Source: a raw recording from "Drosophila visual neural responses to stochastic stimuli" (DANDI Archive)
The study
The authors imaged neurons of the motion-detection circuit in the optic lobe of living fruit flies viewing visual stimuli. They altered ion channel expression in single cell types to ask how the timing of excitatory and inhibitory inputs sets the speed tuning of motion detection. Direction-selective T4 cells receive excitation from Mi1 and Tm3 and inhibition from Mi4 and CT1.

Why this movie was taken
It is a control recording (female, Mi4_GC6f, no manipulation listed), alongside flies with RNAi against the calcium channel cacophony in Mi4. One panel shows two-photon fluorescence (930 nm excitation) of GCaMP6f in Mi4 neurons, brighter when calcium rises. The 195 frames cover 0-59.69 s, about 0.31 s apart, each averaging 4 raw frames (raw 7833-8612 of 11369), which hides faster changes. Times assume 13 Hz; the series header says 3 Hz, taken to be an error. Stimulus content and times for this clip are not stored, and the scale is not recorded. Frames appear already motion-corrected (possible black margins or jumps), with 1 px smoothing, fixed contrast and 2x enlargement. Horizontal stripes or uniform flicker are probably stray stimulus light. The clip was not chosen for its content.

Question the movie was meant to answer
Does Mi4 fluorescence change during the clip, and if so where, when and how uniformly across the field?

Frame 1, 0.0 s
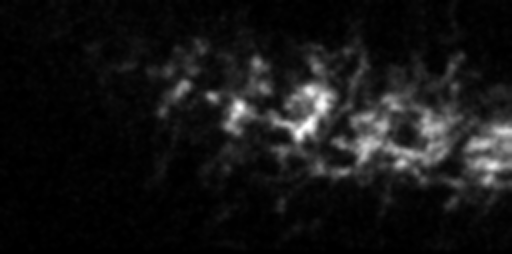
Mi4 neurons are columnar medulla cells, roughly one per visual column, so neighbouring cells sample neighbouring points in space. Other work shows that they release GABA and respond to local brightening with relatively slow, sustained calcium rises. In the deepest medulla layer they inhibit T4 dendrites, offset from the Mi1 and Tm3 excitation, and the delay between these inputs helps set which direction and speed T4 prefers. Cacophony, a voltage-gated calcium channel, probably shapes how Mi4 depolarisation becomes calcium entry and transmitter release. This unmanipulated female supplies the normal calcium behaviour against which cacophony knockdown is compared.

Here the Mi4 arbors form a patchy band, with bright clumps that are probably varicose terminals and dendritic tufts clustered by column. Some clumps curl around dark cores, likely occupied by unlabelled processes of other cells, while thin neurites leave the band on both sides and probably link arbors in different layers. The layer cannot be assigned from this view alone.

GCaMP6f is already visible in these arbors, but unevenly: some clumps far outshine their neighbours. One frame cannot separate high calcium from more indicator, denser membrane or better focus, so this is only a starting level; activity must show as change over time.

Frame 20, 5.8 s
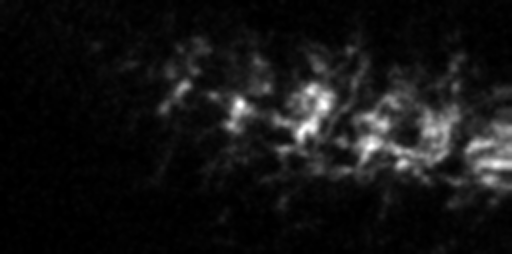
Mi4 calcium stays near its starting level for about four seconds and then probably sags a little: by 5.8 s the thick arbors are somewhat dimmer than at 3-4 s, and the sparse arbors at the dim end have lost more. Because the dimming is shared by several columns and most arbors keep their outlines, a modest fall in tonic calcium is likelier than one cell switching off. No wave passes from column to column. The clumps that outshone their neighbours at the start still do, so those differences last for seconds; they could reflect lasting calcium differences, or simply more indicator or denser membrane.

The clearest local change is in the arbor at the bright end of the band, where an outer strand dims unsteadily while the strand below it stays bright. Calcium could differ between branches, but this arbor also changes shape, so a slight shift in focal depth is at least as likely.

Mi4 is thought to signal with graded voltage changes, so steady fluorescence does not mean silence. The stimulus at this time is unknown.

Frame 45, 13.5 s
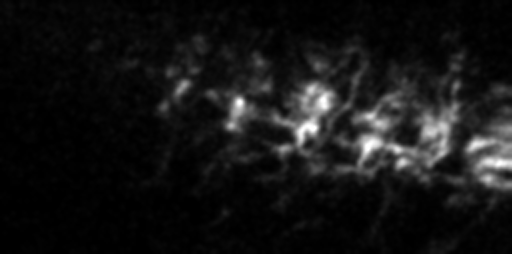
Mi4 calcium probably rises across many columns at once between about 10.2 and 12.5 s. Before that, the sparse arbors at the dim end fade steadily to a low at about 10 s while the thick arbors stay level. Then the outer clumps brighten by about 60%, the compact varicosity by about a quarter, and the thick arbors by about 5-12%. The gain is still present at 13.5 s.

The arbors brighten without being redrawn: outlines and fine texture stay the same, which is what more calcium in the same processes should look like and what a change of focal depth should not. The ranking of bright and dim arbors is unchanged, because the rise scales existing structure.

In other recordings, Mi4 responds to local brightening with slow, sustained calcium rises. A rise that builds over two seconds and holds fits that, so a visual stimulus is a plausible trigger, although its timing is not recorded. The much larger relative change at the dim end could mean a stronger response there, a lower starting calcium level, or some contribution from tissue movement.

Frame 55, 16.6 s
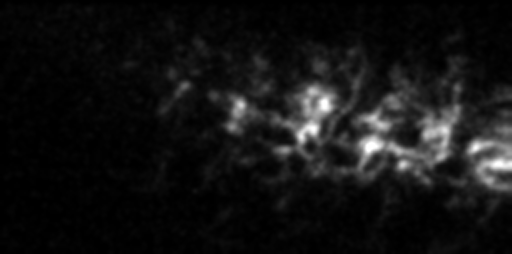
Mi4 calcium probably begins to fall back in the columns toward the dim end. The isolated clumps hold until about 15 s, then lose roughly 30% by 16.6 s, and the compact varicosity nearer the centre loses about a fifth. The thick central and bright-end arbors slip by only a few percent and keep their order.

These arbors dim without changing outline, while the lower stretch of the long central neurite stays bright. That pattern favours a waning calcium response over defocus, which should have blurred thin processes too. The faint tufts and fine processes near the clumps do weaken with them, so a small tilt at this end of the band could still add to the fade.

The rise has therefore lasted about four to five seconds in these columns. A sustained but finite calcium rise is expected if the light that drove it has ended or dimmed. Neighbouring columns view neighbouring points, so they could also lose their drive at different moments.

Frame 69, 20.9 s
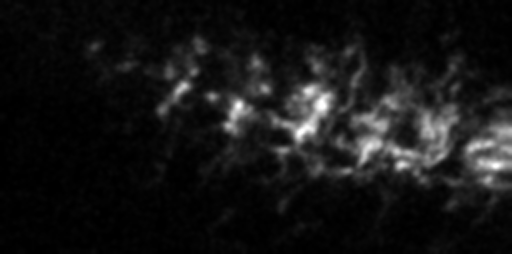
Mi4 calcium probably falls and then rises across the whole field, and the tissue shifts only afterwards. From 16.6 to about 19.7 s the thick arbors lose 10-15% together while keeping their outlines. The rise starts at 20.0 s: by 20.3-20.6 s the thick arbors have gained 6-12%, the compact varicosity about a quarter, and the outer clumps have doubled. No strand has been redrawn by then, so a shared calcium response is the better explanation for this first half second. It begins about ten seconds after the previous rise, as a repeating stimulus would produce.

At 20.9 s the arbors also change shape. The loop around a dark core below the large central arbor becomes a solid oblique process, the long neurite loses its lower stretch, and the strands at the bright end rearrange. This is a real displacement of the tissue, probably in depth or tilt, and it could add to the brightening from here on. The fly may have moved in response to the same event that drove Mi4, but nothing here reports its movement.

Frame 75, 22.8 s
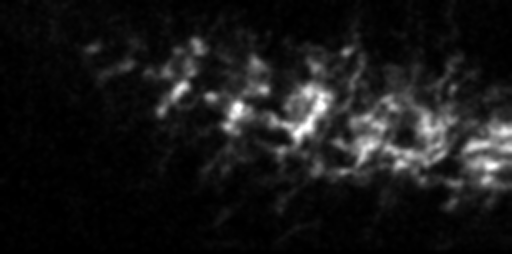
Mi4 fluorescence keeps climbing through these two seconds. Apart from a brief flicker around 21.2 s, the thick arbors gain a further 6-9% from about 21 to 22.8 s, the compact varicosity about 10%, and the dim-end clumps about 20%, with small outer varicosities now well defined. Because all columns climb together, a continuing Mi4 calcium response is probable, and its slow build fits the sustained character described for this cell elsewhere.

The size of the rise is less certain than its presence. The tissue has just shifted, and different parts of the cells are in view: the small spot at the top of the long neurite brightens sharply, and a thin loop reappears beside the oblique process. The dim-end gain in particular may combine calcium with arbors that now lie better in the focal plane.

In the arbor at the bright end, the lower strand condenses into a compact bright spot by 22.5 s and the uppermost strand brightens. This arbor was redrawn by the shift, so these local changes cannot be assigned to calcium.

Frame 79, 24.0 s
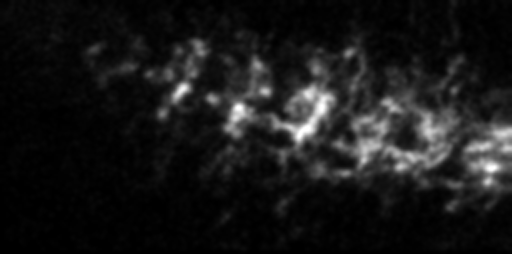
Mi4 calcium appears to be held at its raised level. The thick arbors stay about 25-30% above their low at 19.7 s with no further climb, the compact varicosity gains only a few percent more, and the tuft above it and the outermost clumps creep upward. A plateau of this kind is what a sustained Mi4 response to maintained light would look like, though the stimulus is not known.

The next arbor toward the bright end hardly changes in total brightness. Its wedge-shaped varicosity looks more diffuse by 24.0 s, while the strands just above it open into a clearer ring. A redistribution of fluorescence without a change in amount points to slow movement through the focal plane.

At the bright end, the compact spot noted earlier persists while blending with its strand, and a second spot below it becomes distinct. Persistence with changing shape does not establish a calcium response in a single varicosity.

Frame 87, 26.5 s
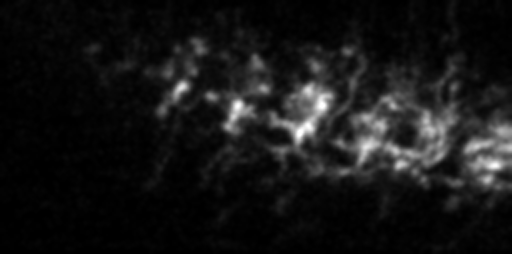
The raised Mi4 fluorescence peaks at about 24.6-24.9 s and then falls across the field. By 26.5 s the thick arbors are down by about 5%, the compact varicosity by about 12%, and the dim-end clumps by about a quarter, the outermost by nearly half. The high state has therefore lasted about five seconds from its onset near 20 s, similar to the earlier rise, and a calcium response that ends when its drive ends is the simplest explanation for all columns turning down together.

Tissue movement is also under way. The long neurite between the central arbors sharpens and regains the lower stretch it lost at 20.9 s, and the bright-end strands rearrange as the uppermost one dims. The arrangement set by the shift is drifting back, so part of the local fading, especially at the bright end and in the outermost clumps, probably comes from arbors leaving the focal plane.

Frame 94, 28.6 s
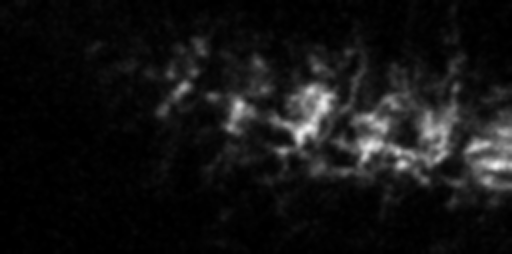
Mi4 calcium probably keeps falling in all columns, including those at the bright end. Over these two seconds the central and bright-end arbors each lose about 7-8%, the compact varicosity between the outer clumps and the large central arbor about 16%, and the outer clumps about 12%. Nearly all keep their outlines, so a shared decline toward the pre-response level explains this better than defocus.

The compact varicosity is the clearest single case: it is bright at 27.1 s, dimmer by 27.7 s and has not recovered by 28.6 s, and the tuft above it weakens too. The dimming of thin processes below does not argue against calcium here, because the thick arbors dim at the same time and those processes belong to the same cells.

The outer clumps flicker on the way down, with the beaded tuft briefly brighter near 28.3 s, and strands at the bright end become more sharply separated. Slight movement is probably superimposed on the decline.

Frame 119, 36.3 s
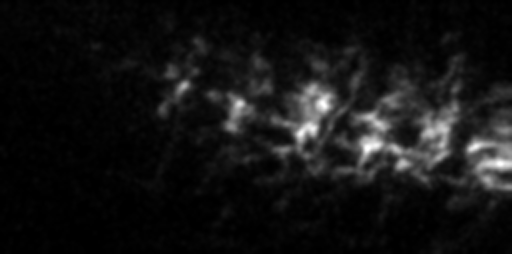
Mi4 calcium probably rises again across columns, in a smaller and less tidy response. After a brief bump at 29-29.5 s, the thick arbors climb to a high at about 32-33 s, roughly 4-12% above their level at 28-29 s, and the compact varicosity gains about 12%. Most arbors keep their outlines up to this high, which favours calcium. It again comes about ten seconds after the previous rise.

The outer clumps follow a different course: they dip at 29.5 s, brighten at 31-32 s, then fade to below their starting level by 36.3 s. The arbor beside the bright end has two peaks, near 32 and 35 s. Columns may differ in when they are driven, since each views its own point in space.

Slow drift of the tissue continues beneath this. A thin neurite becomes traceable below the outer clumps, the lower part of the large central arbor opens around a dark core from about 33.8 s, and the bright-end arbor gradually loses its upper strands while the lower ones join into a hooked loop.

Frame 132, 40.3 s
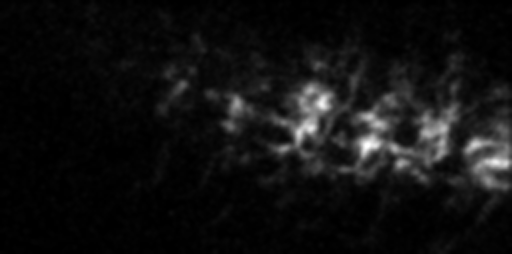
Mi4 calcium probably falls across the whole field. Over these four seconds the central arbors lose about 8%, the arbors toward the bright end 11-13%, the compact varicosity nearly a quarter, and the outer clumps more than that. The hooked loop at the bright end keeps its form but dims, so this is not a level held steady.

The arbors keep their outlines almost exactly and do not lose fine detail as they dim. Defocus should soften them, so a shared decline in calcium is the better explanation; it continues the fall that began after about 35 s, as the preceding response ended.

The dim end shows the largest relative loss. The elongated varicosity fades mostly by 37.5 s and is a thin streak by 39.1 s, while the compact varicosity and the tuft above it dim more gradually. These sparse arbors may swing further because their resting calcium is lower or their response stronger. Slight tilt could also exaggerate their fade, and the faint processes nearby shift a little in clarity.

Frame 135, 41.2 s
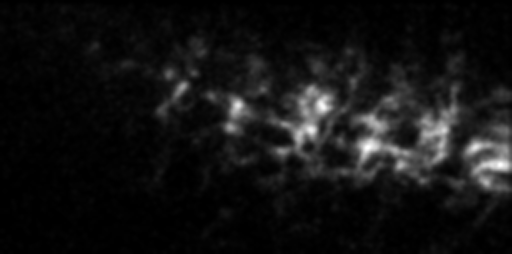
Mi4 calcium probably starts to rise across columns again. The thick arbors reach their low at 40.3-40.6 s, then gain about 9% by 40.9 s and hold it at 41.2 s. The compact varicosity brightens by about 30% and the elongated outer varicosity by about 60%, both beginning at 40.6 s. The dim-end fade was therefore reversible and belonged to a field-wide low.

The arbors brighten in place. Outlines match those of a second earlier and the fine detail is no crisper than before, so more calcium in the same processes explains the change better than tissue returning to focus. GCaMP6f can follow a rise this fast. A faint process between the two dim-end varicosities and a thin curved neurite beside the outer one also become visible, as expected if the neurites of these cells brighten with their varicosities.

The rise comes about ten seconds after the last one, strengthening the impression of a periodic drive, probably a repeating visual stimulus.

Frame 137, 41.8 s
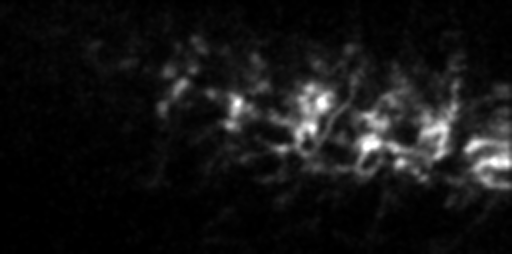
The Mi4 rise continues in every column. Over this half second the thick arbors gain another 9% or so, reaching about 20% above their low at 40.6 s, while the compact varicosity is up by more than a third since that low. The arbor beside the bright end brightens into a strong angular strand, the closed loop below the bright varicosity of the next arbor inward stands out, and the long central neurite can be followed as one thin process.

Although the view looks clearer, the outlines are those seen at the low and the fine detail sharpens only slightly. Most of the change is therefore brightness added to the same structure, which makes this one of the cleanest cases for a calcium response shared across columns. Slightly steadier tissue within the frame may help.

Seen this way, some thick clumps are probably thin neurites folded around unlabelled processes, with beads along them that are likely synaptic varicosities. At the dim end, the elongated varicosity looks like two beads and keeps the brightness it regained.

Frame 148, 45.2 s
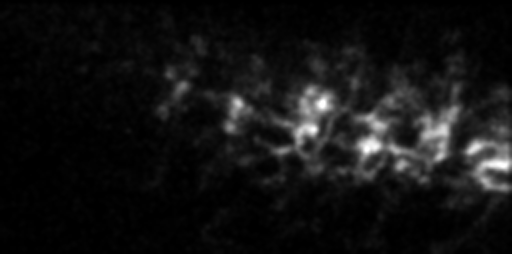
Mi4 calcium probably stays raised until about 44 s and then eases back. Between about 42 and 45 s the thick arbors lose 6-8%, the compact varicosity about 18%, and the outer clumps about a quarter, with outlines preserved. The brightest strand of the hooked loop holds best. The response has thus lasted roughly four seconds, like the earlier ones.

The arbor beside the bright end also changes in texture: its angular strand softens by 44.0 s, partly sharpens at 44.6 s and is diffuse again at 45.2 s. Calcium could change its brightness but would not widen and narrow the strand, so small movements continue on top of the decline.

At the dim end, the elongated varicosity stays bright through 44.3 s, then weakens quickly by 45.2 s. The upper stretch of the long central neurite becomes indistinct as well. Because the thick arbors fall at the same time, a waning calcium response is likelier than movement alone, although movement may exaggerate the fade in these sparse processes.

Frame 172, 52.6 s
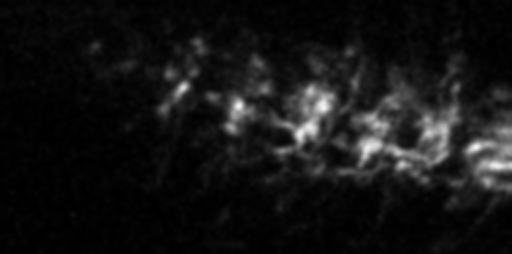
Mi4 calcium probably falls to its lowest level of the recording so far and then rises in all columns. From 45.2 to about 49.5 s the thick arbors lose 8-13%, the compact varicosity about a fifth, and the outer clumps about half; the elongated varicosity is only a trace by 48.9-50.2 s. From about 49.8 s everything turns up: by 51.1 s the thick arbors have gained 6-12%, the compact varicosity more than a quarter, and the outer clumps about three quarters. The thick arbors and compact varicosity keep their outlines, so a shared calcium rise is the better reading. It starts a little over nine seconds after the last.

After a pause near 51.5-52.0 s, a second step comes with movement. Between 52.0 and 52.9 s the ring under the large central arbor closes into a solid oblique process, the long neurite loses its lower stretch, the bright varicosity in the next arbor becomes a wedge, and the bright-end loop turns into stacked strands. Brightening here mixes calcium with a new slice of the cells.

A similar shift followed a rise at 20.9 s, so tissue movement may itself be linked to the events that drive Mi4.

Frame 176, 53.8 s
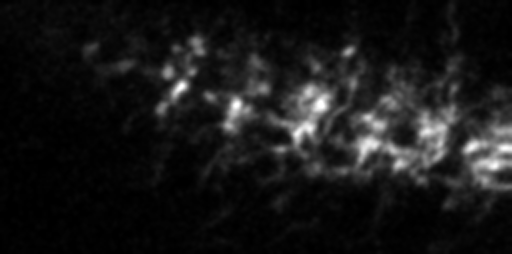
Mi4 fluorescence climbs again in every column, most clearly in the last frame. The thick arbors hold level to 53.5 s and then brighten by nearly a tenth at 53.8 s, while the dim-end clumps and the compact varicosity climb more steadily through the second. Fine detail is no crisper at 53.8 s than just before, so the step is probably a further calcium rise on top of the one that began near 50 s, and not simply better focus.

The small varicosity above the long central neurite roughly doubles its signal, and the thin neurite above the arbor beside the bright end strengthens. Both lie in processes that came into view with the shift at 52.6 s, so calcium and depth cannot be separated there.

The long neurite regains its lower stretch while the outer clumps stay bright, so these parts do not simply alternate in the focal plane. The tissue is probably still settling, by tilt or sideways movement, while calcium rises.

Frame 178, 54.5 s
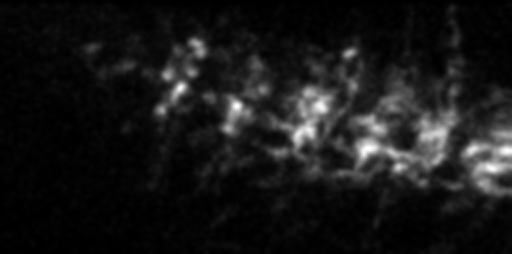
Mi4 calcium appears to be held at its raised level over this half second: the thick arbors keep the brightness they gained at 53.8 s and the dim-end varicosities stay strong, with the ranking unchanged.

The upper part of the arbor beside the bright end condenses at 54.2 s and spreads by 54.5 s, a local change too brief to count as a sustained response in that cell. The neurite rising from this arbor strengthens markedly and becomes easier to follow as a chain of beads. A calcium rise entering that neurite is possible, but it was out of view before the shift at 52.6 s, so its progressive entry into the focal plane is at least as likely.

The fine processes below the band brighten along with the arbors, as expected if the whole of each cell is raised. The strand joining the arbor to its inner neighbour also becomes more continuous, which fits slight continuing movement.

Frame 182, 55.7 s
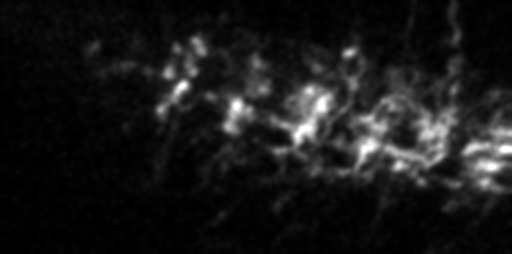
Mi4 fluorescence edges up again by about 4-8% in most columns and reaches its highest level of the recording so far at about 55.7 s, so the raised calcium state that began near 50 s is still building or being held. The bright-end arbor stays level.

At 55.7 s several arbors are also redrawn. Around the dark core between the arbor beside the bright end and its inner neighbour, a thin arch appears above and the connecting strand below narrows into one continuous, angled process. The core is therefore probably an unlabelled process or bundle that Mi4 neurites wrap around. The large central arbor's two clumps join into an oblique process, and the lower strands at the bright end break into separate spots.

Calcium would not narrow some strands and break up others within one 0.3 s frame, so a quick tissue shift is superimposed on the raised level. The beaded neurite above the band continues to brighten, either from calcium or because more of it lies in the focal plane.

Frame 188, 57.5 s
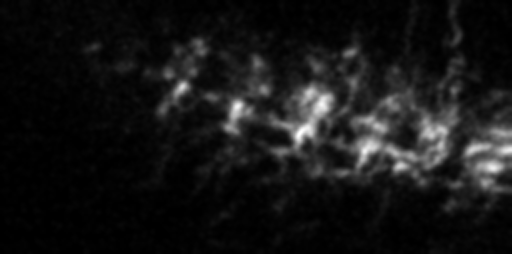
Mi4 calcium probably falls across the whole field after its peak near 56 s. From about 56.0 to 57.5 s the thick arbors, including the stacked strands at the bright end, lose 10-15%, the compact varicosity about the same, and the outer clumps more than a third. Much of the thick-arbor drop comes in the last frame. Outlines are largely preserved, so the end of a shared calcium response explains it better than defocus. The high state has lasted about seven seconds from its first rise near 50 s, or about four from the second.

The beaded tuft at the dim end fades from about 56.0 s, while the elongated varicosity below it stays bright through 57.2 s and is weaker at 57.5 s. Neighbouring varicosities may lose calcium at slightly different rates, or lie at different depths.

The arch around the dark core softens from 56.0 s, so the sharp view at 55.7 s was brief. The core itself persists, supporting an unlabelled structure enclosed by Mi4 neurites.

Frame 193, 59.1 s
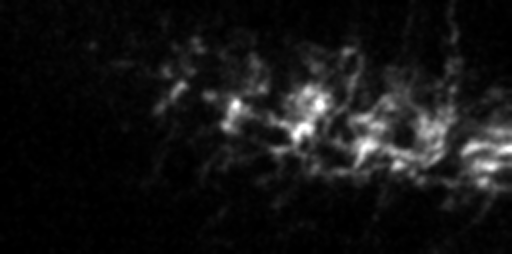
Mi4 calcium levels off in the thick arbors after the shared fall: the central varicosities and the stacked bright-end strands stay within a few percent from 57.5-58.1 s to 59 s. The dim end keeps declining. The beaded tuft and the elongated varicosity lose about another 30%, while the compact varicosity beside them slips by only about 5%. The outer columns are therefore slower or deeper in their decline, as in earlier episodes, and a continuing calcium fall there is plausible because their outlines persist.

In the large central arbor, fluorescence gathers into a compact spot from 58.5 s and the lower clump is briefly brighter at 59.1 s. A local calcium rise could do this, but the oblique process joining the clumps thins at the same time, and the long neurite and the small loop at its top sharpen, which favours a focal shift. The beaded neurite above the band continues to fade from its peak near 56 s.

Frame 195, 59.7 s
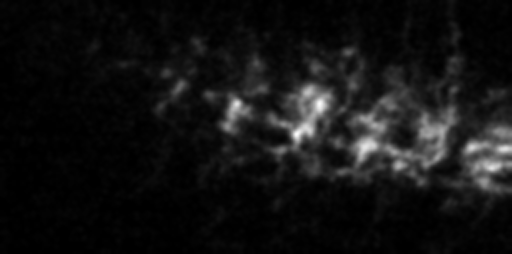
Mi4 arbors lose a further 7% or so together in the last 0.6 s, and the outer clumps nearly a fifth. By the end the thick arbors are 11-19% below their peak near 56 s and the outer clumps about 60% below it, with the thick outlines little changed, so a shared fall in calcium is likelier than defocus. The compact spot in the large central arbor weakens and spreads too; that spot was not a sustained response. The clip ends before a new rise can be seen.

Over the whole minute, Mi4 has probably responded in five shared episodes, beginning near 10, 20, 29, 40.5 and 50 s. Each raised the thick arbors modestly and the dim-end arbors much more, lasted about four to seven seconds and then declined. The regular spacing suggests a repeating visual stimulus, but its times are not stored. Two tissue shifts, near 20.9 and 52.6 s, came after the rises had begun and inflate the two largest episodes.

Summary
Mi4 neurons are columnar medulla cells. In other work they release GABA, respond to brightening with slow, sustained calcium rises and contact the base of T4 dendrites (PMC6338461), helping set T4's motion tuning. Here their varicose arbors were already fluorescent at 0.0 s, which fits tonic calcium but also depends on how much GCaMP6f each cell holds.

Mi4 fluorescence then rose and fell across all columns about every ten seconds. Rises began near 10, 20, 29, 40.5 and 50 s, stayed up for about four to seven seconds and declined. In the thick arbors the field-wide level swung by about 4-20% in most episodes and about 30% in the two largest. The sparse dim-end arbors changed much more, often by half or more. Outlines stayed the same as the rises began at 10, 20, 40.5 and 50 s, and brighter frames were not sharper, so shared calcium changes probably explain most of this. At 20.9 and 52.6 s the tissue also shifted, which redrew the arbors and inflated those two episodes.

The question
Yes, Mi4 fluorescence changes, in time with the same events across the field but unequally. Lows at 19.7, 40.3-40.6 and 49.5 s and highs at about 24.6, 42 and 56 s occur in central, bright-end and dim-end arbors together. The cleanest case is 40.6-42 s: thick arbors gain about 12-23%, the compact varicosity nearly half and the outer clumps about 60%, with unchanged outlines. Four of five other recordings from this dataset, controls and cacophony knockdowns alike, also vary with a period near ten seconds, so a common stimulus schedule is probable. Stimulus times are not stored, so the movie cannot show what drove the rises, and without a calcium-insensitive reference the exact size of each one, especially at the dim end, stays uncertain.

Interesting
1. The dim-end arbors swing several times more, in relative terms, than the thick arbors. Those columns may respond more strongly or rest at lower calcium, and so inhibit T4 unequally over time. My confidence is moderate that the difference is partly calcium, because it appears when outlines are unchanged, but depth also contributes. Co-expressing a calcium-insensitive red marker and mapping each column's receptive field would test it.

2. The two large tissue shifts each followed the start of a rise, by about one second near 20.9 s and two to three seconds near 52.6 s. The fly may move in response to the stimulus, or movement and Mi4 activity may share a cause. Two occurrences are too few to decide. Filming the body while recording stimulus times would separate these.

3. Mi4 neurites surround a dark core between two bright-end arbors throughout the clip. They may wrap an unlabelled bundle, perhaps the partners of one column. I am fairly sure the gap is real, but unsure what fills it. A second-colour label for Mi1, Tm3 or T4, or electron microscopy reconstructions, could identify it.

